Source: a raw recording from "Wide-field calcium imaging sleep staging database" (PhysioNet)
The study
A collection of widefield GCaMP recordings from 12 mice at 16.81 Hz, divided into 10 s epochs that the authors scored as wake, NREM sleep, REM sleep or artefact. As the database name says, it is for sleep staging from calcium images.

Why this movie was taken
It is one recording of many, not chosen for what it shows, and may be uneventful. The one-minute excerpt was picked to hold a change of state if there was one; the authors scored all six of its epochs as awake. It shows the whole dorsal cortex of live mouse Ms11 in one panel, front apparently up. GCaMP reports calcium; single cells are not resolved. Mid-grey is baseline, white +1.5%, black -1.5%; outside the brain is black. The whole-brain mean appears to have been removed, so shared slow waves are hidden and regions can look opposed. The 504 frames cover 0 to 60 s, each the mean of 2 original frames (about 0.12 s). Images are enlarged 4-fold; one contrast is used throughout. Spatial scale, exact genotype and any stimulus are not stated.

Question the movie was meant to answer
How does calcium signal vary across the dorsal cortex over this minute, and do its patterns relate to the scored state?

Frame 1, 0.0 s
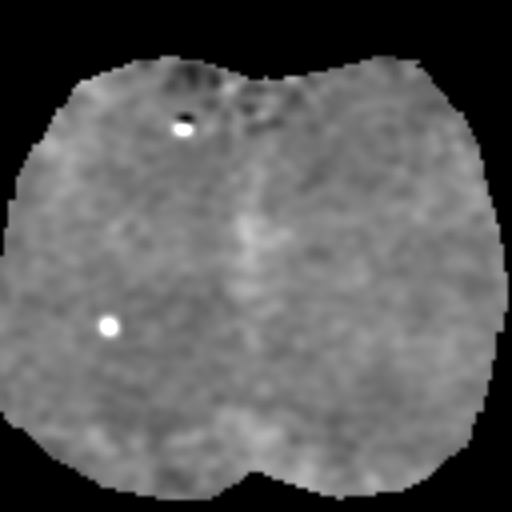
The whole dorsal cortex of a live mouse is in view: frontal and motor areas in front, somatosensory cortex to the sides, retrosplenial cortex flanking the rear midline, and visual areas behind. When neurons spike, calcium enters through voltage-gated channels and binds GCaMP, so each point reports the pooled activity of many cells and their processes, smoothed by the sensor's kinetics. Thalamic input, local recurrent circuits and callosal fibres link these areas, which is why matching regions of the two hemispheres often rise and fall together. In other work, awake cortex shows shifting, region-specific patterns tied to movement and arousal, whereas NREM sleep brings large slow waves. The recording asks whether such patterns can identify state; here subtraction of the whole-brain mean would hide a wave shared by all areas.

At this moment the cortex is close to baseline, with no large region strongly active relative to the rest. Signal is modestly raised along the central midline and in patches at the rear, and lowered near the frontal edge. The midline strip overlies the sagittal sinus, so blood or motion may contribute. The two saturated spots are too sharp for regional activity and are probably surface or pixel artefacts. One frame neither confirms nor challenges the wake score.

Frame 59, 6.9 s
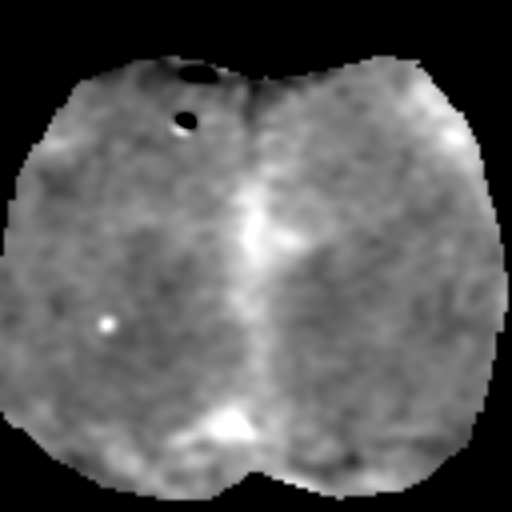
The mouse probably makes a brief movement almost at once, and activity at the frontolateral edges is entangled with such movements. By 0.7 to 0.8 s the rear margin drops below -1.5% in places, most deeply over one hemisphere, and largely recovers by 1.1 s; dips so fast and strand-like suit shifted blood or tissue in the rear veins better than silenced visual cortex. The anterolateral edges of both hemispheres brighten together from about 0.5 s, just before that drop, and fade by about 1.6 s. They rise abruptly together again at 4.6 s, one frame before another rear deficit over one hemisphere, and by 6.9 s one side is much stronger. Orofacial sensorimotor populations recruited on both sides with face or jaw movement could produce this, but edge displacement could too, and behaviour was not shown.

The midline signal, raised at first, is lost at about 1.1 s, then builds from 3.5 s over several seconds, ending with a side branch and a compact patch at the rear. Medial motor and retrosplenial neurons may contribute, but the slow build-up and vein-like shape make blood-volume change in the sagittal sinus and its tributaries, or brain motion, at least as likely. The frontal paired spot also changes gradually, favouring a shifting surface feature over a bad pixel. A moving mouse would fit the wake score, but this does not prove it.

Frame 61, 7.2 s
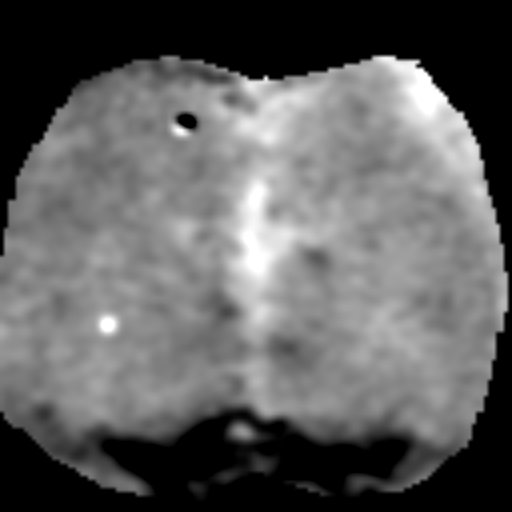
The mouse probably makes an abrupt movement here that shifts the brain or the blood in its large veins, rather than the cortex silencing its rear areas. Small deficits appear along the rear margin of both hemispheres at 7.0 s. By 7.2 s they merge into a sharply bounded band below -1.5%, swallowing most of the patch that was bright at 6.9 s. Neither GCaMP unbinding nor local inhibition would readily produce so fast and hard-edged a drop, and the band lies roughly where the transverse sinuses run.

The midline strip and its side branch surge at 7.0 s and recede by 7.2 s, so slow blood-volume change cannot be the whole explanation I gave earlier; motion now looks likelier. The slight rise across the remaining cortex probably reflects mean subtraction offsetting the rear loss. One anterolateral edge stays high while its partner fades, so frontolateral sensorimotor activity remains possible but is harder to separate from motion. Movement would fit wakefulness.

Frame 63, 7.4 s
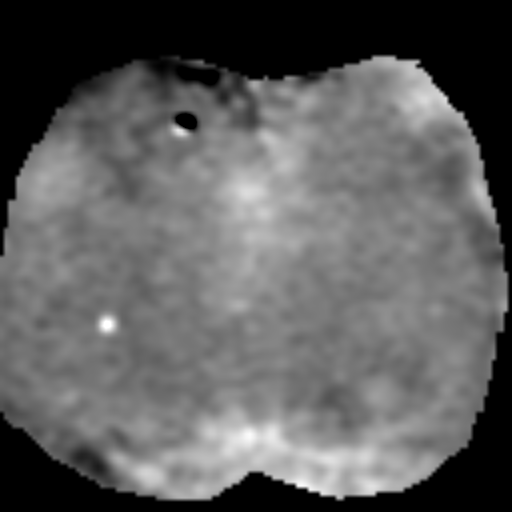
The disturbance reverses within about a quarter of a second, which fits brain or venous blood rebounding after an abrupt movement better than visual and retrosplenial neurons recovering from suppression. The rear deficit first clears unevenly, lingering over one hemisphere at 7.3 s, and by 7.4 s the rear margin on both sides lies above baseline. The deficit present along the frontal edge at 6.9 s, which had cleared while the rear was lowest, meanwhile returns, mainly in one hemisphere, so front and rear swing with opposite sign, as a rocking of the brain might produce. A shadow crossing the skull remains possible.

The midline strip nearly vanishes by 7.3 s, then partly returns as a diffuse patch over medial frontal cortex. Such a collapse is faster than GCaMP usually releases calcium, further supporting motion. The strong anterolateral edge holds at 7.3 s and fades sharply by 7.4 s, while a faint, broad rise appears in lateral cortex opposite. That rise could be sensorimotor firing, but it is too weak and brief to separate from the disturbance.

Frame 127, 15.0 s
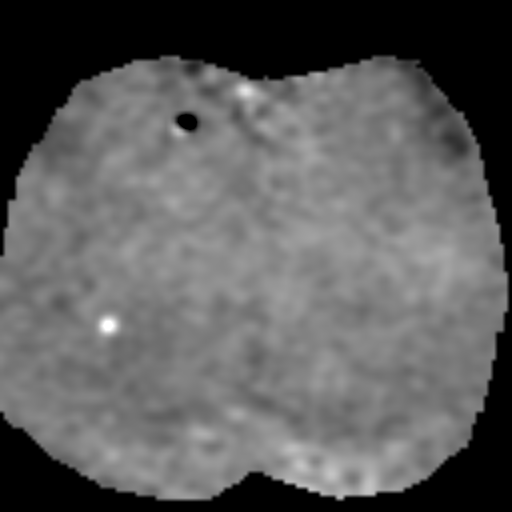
The cortex settles after the probable movement, and weaker regional differences emerge. The rear margin recovers unequally: one side stays slightly raised throughout, while the other falls again until about 8.3 s before settling at a similar level near +0.2%, where both remain for seconds. Mechanical rebound cannot fully explain so lasting a rise. Visual or retrosplenial firing could contribute, as could a slow blood-volume change in the rear veins.

The front corner of the stronger anterolateral edge is not activated anew: it rebounds straight after its dip at 7.4 s, stays near +1% until about 8.6 s while most of the cortex quiets, and reaches baseline only near 11.5 s. Continued firing in frontolateral sensorimotor cortex after the movement is plausible, but because the signal grew out of the jolt, lasting edge displacement is equally so. By 13.7 s it lies below baseline, when its partner is also low.

From 12.5 s a faint rise appears in lateral, probably somatosensory, cortex of that hemisphere, and by 13.7 s it extends toward the midline. It is weak but recurs through 15.0 s, so a modest regional shift is plausible. The midline strip stays weakly raised until about 12.4 s, then disperses. Nothing here contradicts wakefulness, though mean subtraction could hide a shared slow wave.

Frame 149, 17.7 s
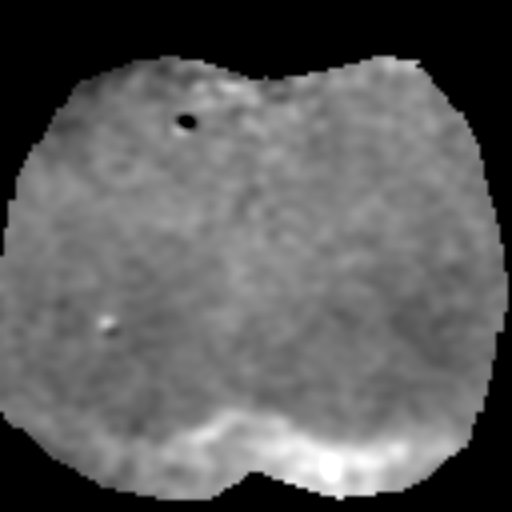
The mouse probably moves again at the end of this interval, displacing the brain or the blood in its rear veins. The rear margin's lingering rise weakens by 16.3 s and stays modest at 17.2 s. By 17.7 s it surges across the midline, strongest over one hemisphere, with a sharp front boundary that suits the transverse sinuses. It has the opposite sign to the 7.2 s deficit, so the displacement may run the other way. The sharp lateral spot shrinks and splits into a bright-dark pair, as a displaced surface feature would, so a bad pixel is now unlikely. Fast visual or retrosplenial firing could still contribute.

Before this, the anterolateral edge that was lowest at 15.0 s recovers within about a second and turns slightly positive, while its partner declines. The weak somatosensory rise recurs until 16.8 s, then gives way to a posterolateral dip at 17.7 s. Mean subtraction may deepen that dip, so it need not mean suppressed firing. Movement would fit wakefulness.

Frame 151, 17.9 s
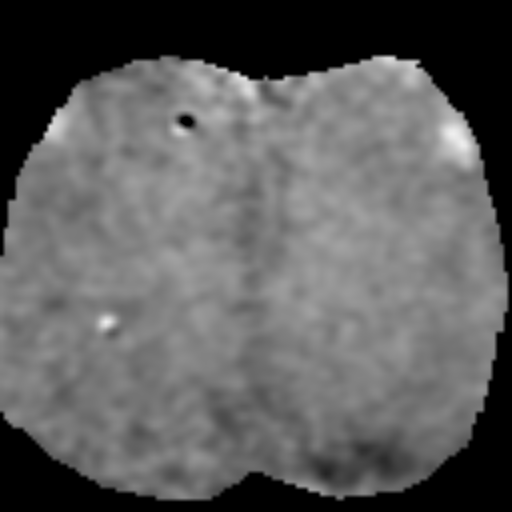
The probable movement reaches its return swing and largely settles within a quarter of a second, while frontolateral sensorimotor cortex may be recruited on both sides. The rear margin flips from its surge to a hard-edged deficit by 17.8 s, with thin light and dark strands suggesting displaced vessels; by 17.9 s only a weaker deficit remains over one hemisphere. GCaMP could not plausibly release calcium that fast, so visual or retrosplenial firing now looks unlikely as the main source. Because the sign reverses within one movement, I should not have inferred an opposite direction from the 17.7 s surge. The posterolateral dip fades with that surge, supporting mean subtraction as its cause.

The anterolateral edges instead keep brightening as the rear settles, more strongly on one side. GCaMP can rise this quickly, so paired orofacial activity accompanying movement is plausible, though edge motion remains possible. The midline turns from a faint rise to a narrow dip, probably shifting sinus blood.

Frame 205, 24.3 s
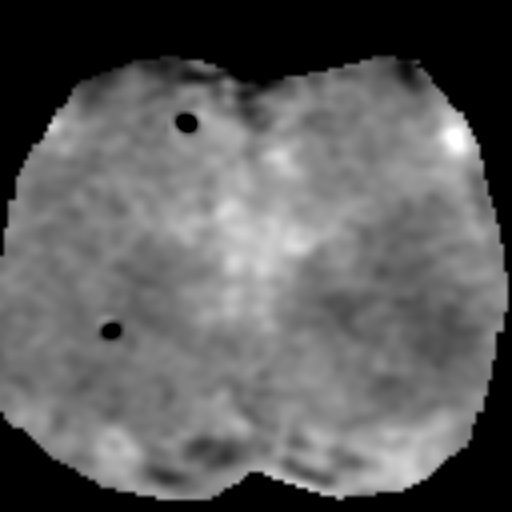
Frontolateral and parietal cortex probably become active without a jolt, before a new disturbance reaches the medial cortex. After 17.9 s the cortex is near baseline by about 19 s. The weaker anterolateral edge then rises slowly for about two seconds and peaks near 21.2 s, alongside a faint, broad rise over medial parietal cortex of both hemispheres; both are gone by 22.2 s. The rear margin stays quiet meanwhile, so regional firing suits this slow change better than brain motion.

A small jolt follows at 23.1 s: the rear dips, the frontal edge rises and both anterolateral edges brighten. The stronger, below baseline at 22.2 s, stays raised afterwards, as orofacial firing or a displaced edge might.

At 24.3 s a stronger medial rise appears within about 0.1 s and spreads in lobes into both hemispheres, while lateral and posterolateral cortex falls, mostly in one. Medial motor and hindlimb sensorimotor neurons may be recruited; in other work, walking activates paw regions (PMC10592480). Yet the rear margin shows vessel-like strands and the frontal edge has flipped to low, so shifting blood or tissue is at least as likely. The lateral region is truly below average, since a subtracted mean lowers all areas equally, but its firing need not have dropped.

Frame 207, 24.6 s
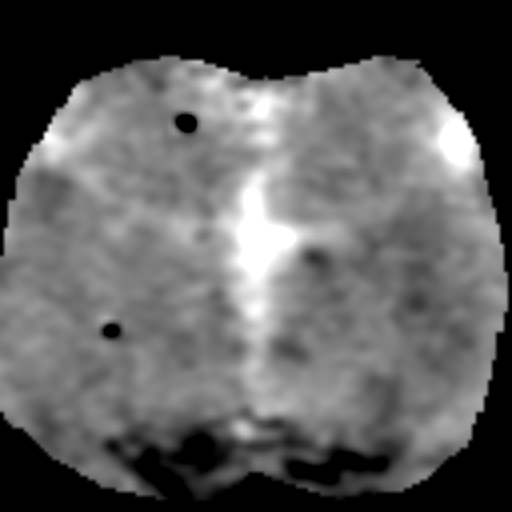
The mouse probably makes another forceful movement, and displaced venous blood or brain now dominates the signal along the midline and rear. By 24.5 s the medial rise exceeds +1.5% and contracts toward the midline, with the same side branch and compact rear patch seen at 6.9 s. That recurrence suits the sagittal sinus and a tributary, so my medial motor explanation at 24.3 s now looks weaker, though the earlier, broader lobes could still include neuronal firing. Unlike at 7.2 s, the strip persists as the rear drops.

The rear deficit starts mainly over one hemisphere, then by 24.6 s crosses both as a dark, vessel-like band, while the medial frontal edge flips from low to high. Lateral dips deepen on both sides at 24.5 s and fade as the rear darkens, as mean subtraction would partly produce.

Both anterolateral edges brighten by 24.5 s; one then partly fades while the stronger holds. Orofacial sensorimotor firing may accompany the movement, but edge displacement remains possible.

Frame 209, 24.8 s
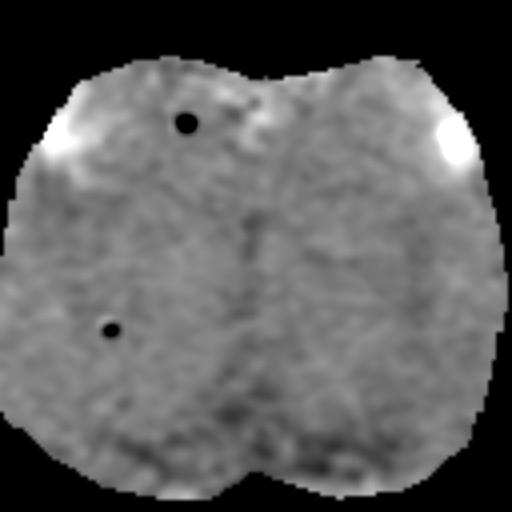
The displaced brain or venous blood swings back to near rest within about a quarter of a second, leaving frontolateral sensorimotor cortex as the clearest activity on both sides. The midline strip and its side branch collapse from above +1.5% to almost baseline by 24.7 s, then turn into a narrow dip. GCaMP usually releases calcium more slowly than that, so little of the strip can have been medial motor firing. The rear deficit outlasts it, still lying across both hemispheres near -1% at 24.7 s and largely clearing by 24.8 s, so the sagittal and transverse sinus regions do not move as one unit.

The anterolateral edges do not follow this rebound: the stronger holds while its partner recovers from its brief fade and spreads inward. As at 17.9 s, paired signal outlasts the jolt, which favours orofacial neurons recruited with movement, although sustained edge displacement or local muscle movement could mimic it. Movement still fits wakefulness.

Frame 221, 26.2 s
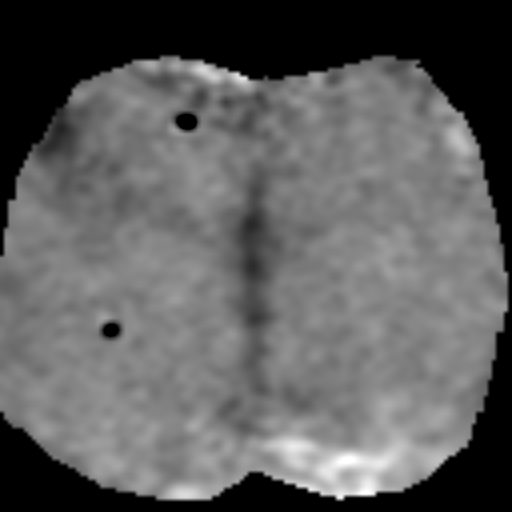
Frontolateral sensorimotor activity probably subsides while the sagittal sinus region stays displaced or filled with extra blood. The weaker anterolateral edge holds until about 25.2 s, then declines over about 0.7 s and is below baseline by 26.2 s. The stronger holds until 25.2 s, drops by 25.3 s and stays slightly raised. The first decline is slow enough for GCaMP to release calcium as firing falls. Its low end point is close to where that edge stood just before the jolt, so it need not mean suppressed firing or delayed blood absorption. The stronger edge's quick drop coincides with the midline change, so motion may contribute there.

The midline falls below -1.5% in places at 25.3 s, with a faint side branch, then partly recovers by 25.8 s but remains low. My 24.8 s reading of a return to near rest was therefore premature. Its narrow, vein-like shape favours the sinus over suppressed medial motor firing. The frontal edge flips from low to high by 25.8 s, and one hemisphere's rear margin stays raised from 25.0 s with fluctuations, suggesting continued movement and slower blood changes.

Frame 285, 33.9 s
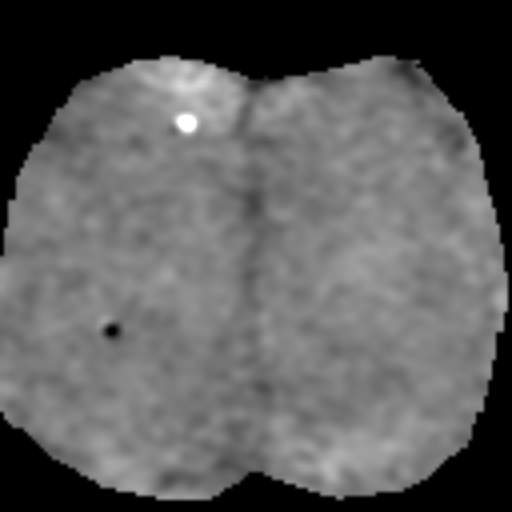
Frontolateral sensorimotor cortex is probably recruited again on both sides, this time slowly and without a jolt. The weaker side's edge is low from 26.2 s and its partner joins it by 28.7 s; both then rise over about two seconds, the weaker side peaking near 30.4 s, with a faint spread into lateral cortex, and the other exceeding +1.5% at its front corner near 30.8 s. Both fall below baseline by 32.6 s and partly recover by 33.9 s. The rear margin shows no abrupt change during this swell, so firing is easier to accept here than during the jolts. The later low resembles the low before the rise, so a delayed blood response is not needed to explain it.

The sagittal sinus region recovers to near baseline by 29.3 s, then dips again along most of its length by 30.5 s and stays low, favouring a slow venous change. The frontal surface spot reverses sign between 31.0 and 31.1 s and stays reversed, yet neither the rear margin, the midline nor the other spot changes then, so a local surface change is likelier than brain movement. The rear margin's rise extends to both sides, then fades slowly, favouring blood volume over jolts. Little regional activity remains, which alone cannot distinguish quiet wakefulness from sleep.

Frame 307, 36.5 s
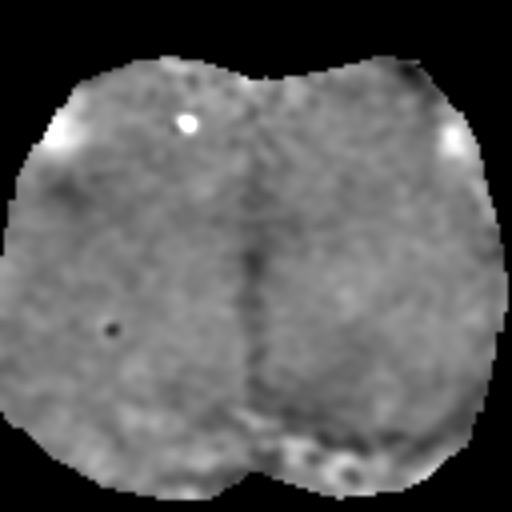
Frontolateral sensorimotor cortex is probably recruited abruptly on both sides as the mouse begins to move again. Both anterolateral edges sit slightly below baseline at 36.0 s, then exceed +1.5% by 36.5 s, a rise GCaMP can follow when many neurons fire together. The two surface spots barely change over that half second, which argues against a large whole-brain shift, though the frontal one is saturated and a poor gauge. A dip just behind one edge could be local suppression, but a displaced vessel or edge could make the same light-dark pair.

The rear veins are disturbed too: over one hemisphere, a faint dark line present from 35.7 s sharpens by 36.5 s into a band with ring-like strands behind it, better suited to displaced vessels than to visual cortex firing. The sagittal sinus dip deepens more slowly. A weak lateral, probably somatosensory, rise in that hemisphere is clearest at 35.7 to 36.0 s, then fades. Resumed movement would fit wakefulness.

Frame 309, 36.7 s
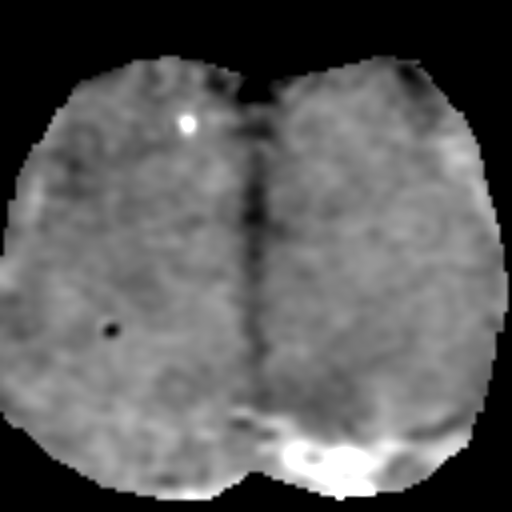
The probable movement now dominates the signal, with displaced tissue or venous blood swinging along the midline and rear. One anterolateral edge collapses from above +1.5% to near baseline by 36.6 s, and its partner fades over about a quarter of a second. GCaMP rarely releases calcium as fast as the first drop, so my 36.5 s reading of abrupt frontolateral recruitment now looks weak on that side; the slower side could still include orofacial firing.

The sagittal sinus region darkens sharply at 36.6 s, and its frontal end drops below -1.5% by 36.7 s. Both rear margins rise at first, but one subsides while the other surges above +1.5%, with vessel-like strands in front of it. Both surface spots stay in place, favouring local edge or blood shifts over whole-brain translation. A diffuse dip in medial visual or retrosplenial cortex, beside the surge, persists more weakly; reduced firing is possible, but nearby venous change is at least as likely.

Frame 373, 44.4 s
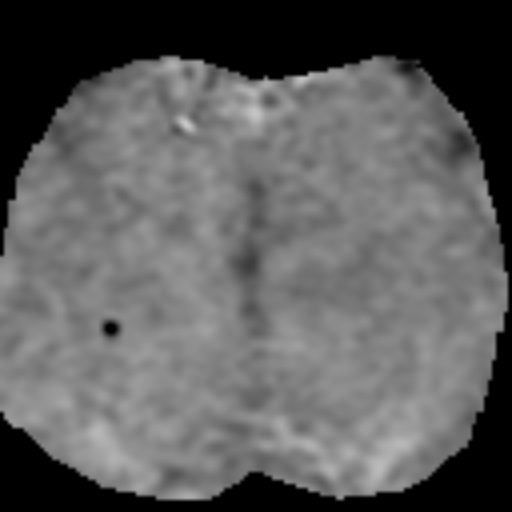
The probable movement continues for about another half second before the cortex settles. By 36.9 s one rear margin plunges below -1.5%, and at 37.0 s the other surges again, while the midline keeps flickering; such alternation suits displaced venous blood or brain. The stronger anterolateral edge rises again from 36.9 s and lasts until about 37.9 s, beyond the last rear swing near 37.3 s, so frontolateral sensorimotor firing remains possible despite its fade at 36.7 s.

The diffuse dip in medial visual or retrosplenial cortex outlasts the swings, is clear in both hemispheres by 39.2 to 40.6 s, and mostly clears by 42 s. Its persistence makes a passing venous displacement, which I favoured at 36.7 s, a less complete explanation; lower firing or slow blood absorption is plausible. Parietal or somatosensory cortex is faintly raised from about 39.5 to 42 s, in both hemispheres, suggesting a modest shift in regional activity.

A smaller jolt comes at 43.1 to 43.4 s, when the rear margin dips and rebounds, most strongly over one hemisphere, and parts of both anterolateral edges change. The midline dip weakens, then sharpens around it, before the medial frontal edge turns positive. The front corner of one edge is low from about 41.5 s. A second movement fits wakefulness; the quiet spells on either side could not be told from sleep.

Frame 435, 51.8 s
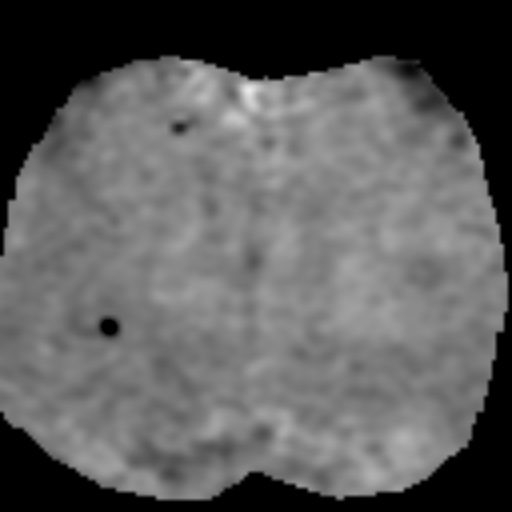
Frontolateral sensorimotor cortex is probably recruited strongly on one side and briefly on the other, just as the mouse makes another abrupt movement. The stronger edge starts to climb at about 47.8 s, jumps above +1.5% at 48.5 s, holds until about 49.3 s and is back at baseline by 49.8 s; its partner rises at 48.5 s and is gone by 49.0 s. The rear margin drops on both sides at 48.8 s and again at 49.1 s, so the burst is not independent of a jolt, but it begins earlier and holds through both swings, which favours orofacial firing over edge displacement alone. Before this, near 45 s, the opposite anterolateral cortex rises more gently without a rear disturbance.

Medial parietal or hindlimb somatosensory cortex rises within about 0.1 s in both hemispheres at 48.8 s, reaches 0.3 to 0.4% by 49.1 s, and remains raised to 51.8 s, while visual cortex is slightly low until about 49.5 s. In other work, hindpaw regions become active with walking (PMC10592480), so a hindlimb or trunk response is the likeliest regional firing here, although mean subtraction during the rear drop adds to its first step.

The sagittal sinus dip weakens and largely clears by 51.5 s, and the medial frontal edge flips from low to high, so venous changes continue. This remains compatible with wakefulness.

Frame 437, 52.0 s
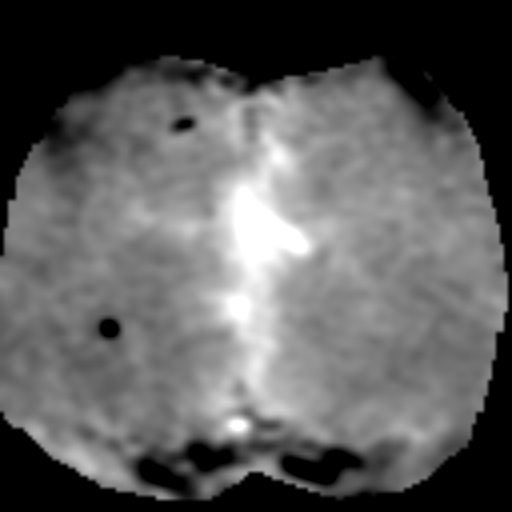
The mouse probably makes its most forceful movement so far, jolting the brain or its venous blood and masking most neuronal activity. The rear margin surges first, at 51.9 s, more strongly over one hemisphere. By 52.0 s it flips to hard-edged, vessel-like deficits below -1.5% on both sides, faster than GCaMP releases calcium. The sagittal sinus region follows, rising from near baseline at 51.9 s to above +1.5% within one distinct frame, with the same side branch and compact rear patch seen at 6.9 and 24.5 s. That repeated shape suits fixed vessels better than medial motor firing.

Both anterolateral edges darken, one below -1.5% with a sharp boundary, instead of brightening as at 17.9 and 24.5 s. This weakens my earlier suggestion that movement regularly recruits frontolateral orofacial cortex, since edge displacement could produce either sign.

The faint medial parietal rise is largely lost by 51.9 s, when mean subtraction would lower it. An abrupt movement would fit the wake score.

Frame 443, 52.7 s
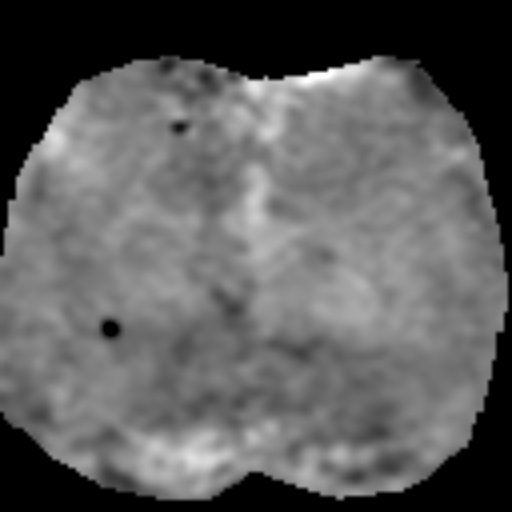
The mouse's probable movement continues as at least two swings in about half a second, then settles enough for weaker cortical contrasts to show. The rear deficits widen through 52.2 s while the sagittal sinus region stays above +1.5% and its signal reaches the medial frontal edge. The rear deficits largely collapse by 52.4 s while the midline only partly fades; both then return at 52.5 s, the rear deficit now over one hemisphere only. The midline fades last, by 52.7 s. GCaMP could not follow such rear reversals, so displaced brain or venous blood remains the best source.

The two frontolateral edges part company. One jumps from dark to bright at 52.4 s, suspiciously as the rear rebounds, yet stays raised through the second swing and fades gradually; the front corner of the other remains below -1.5% in places until 52.6 s. Orofacial firing on one side is possible, but opposite signs during one movement favour edge displacement.

A diffuse dip over medial visual and retrosplenial cortex emerges in both hemispheres from 52.4 s, as after the 36.7 s movement, beside a parietal rise that is clearer on one side. A shift in regional firing is plausible, but mean subtraction and slow blood absorption cannot be excluded.

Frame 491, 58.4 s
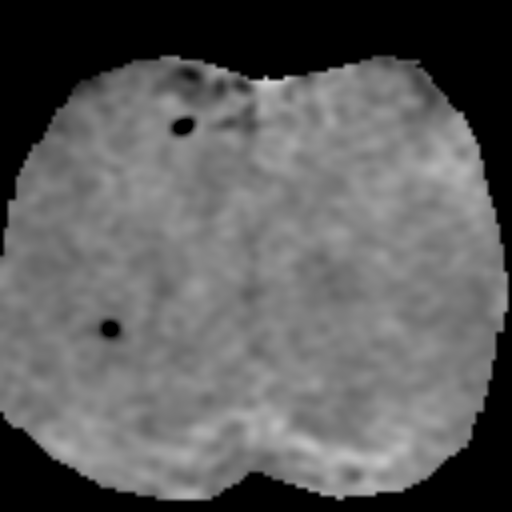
The cortex settles after the strongest movement, with weak regional contrasts fading over seconds rather than snapping back. A last rear deficit appears over one hemisphere at 53.1 s and fades within about a second, so the mouse probably still makes small movements. The medial visual and retrosplenial dip lies in both hemispheres until about 54.5 s, clears by 55.6 s in one and more slowly, by 58.4 s, in the other. In that slower hemisphere the parietal rise spreads laterally, is gone by 54.2 s and gives way to a faint dip that lasts from about 55 to 58 s. A brief regional increase in firing followed by delayed blood absorption could produce this sequence, but lower firing could too.

Both front corners stay raised from about 53.2 to 55 s, longer than a jolt, so frontolateral firing is possible. The central midline falls to baseline near 53.7 s, then is weakly raised again from 54.6 to about 57 s, without the side branch or hard-edged rear deficits. Medial motor firing is possible, though slowly shifting sinus blood would also fit. The anterolateral edges dip, one deeply at 56.5 s.

The rear margin is raised on both sides from about 54.5 s, with vessel-like strands by 58.4 s, favouring slow venous change. No clear change of state appears, consistent with the wake score.

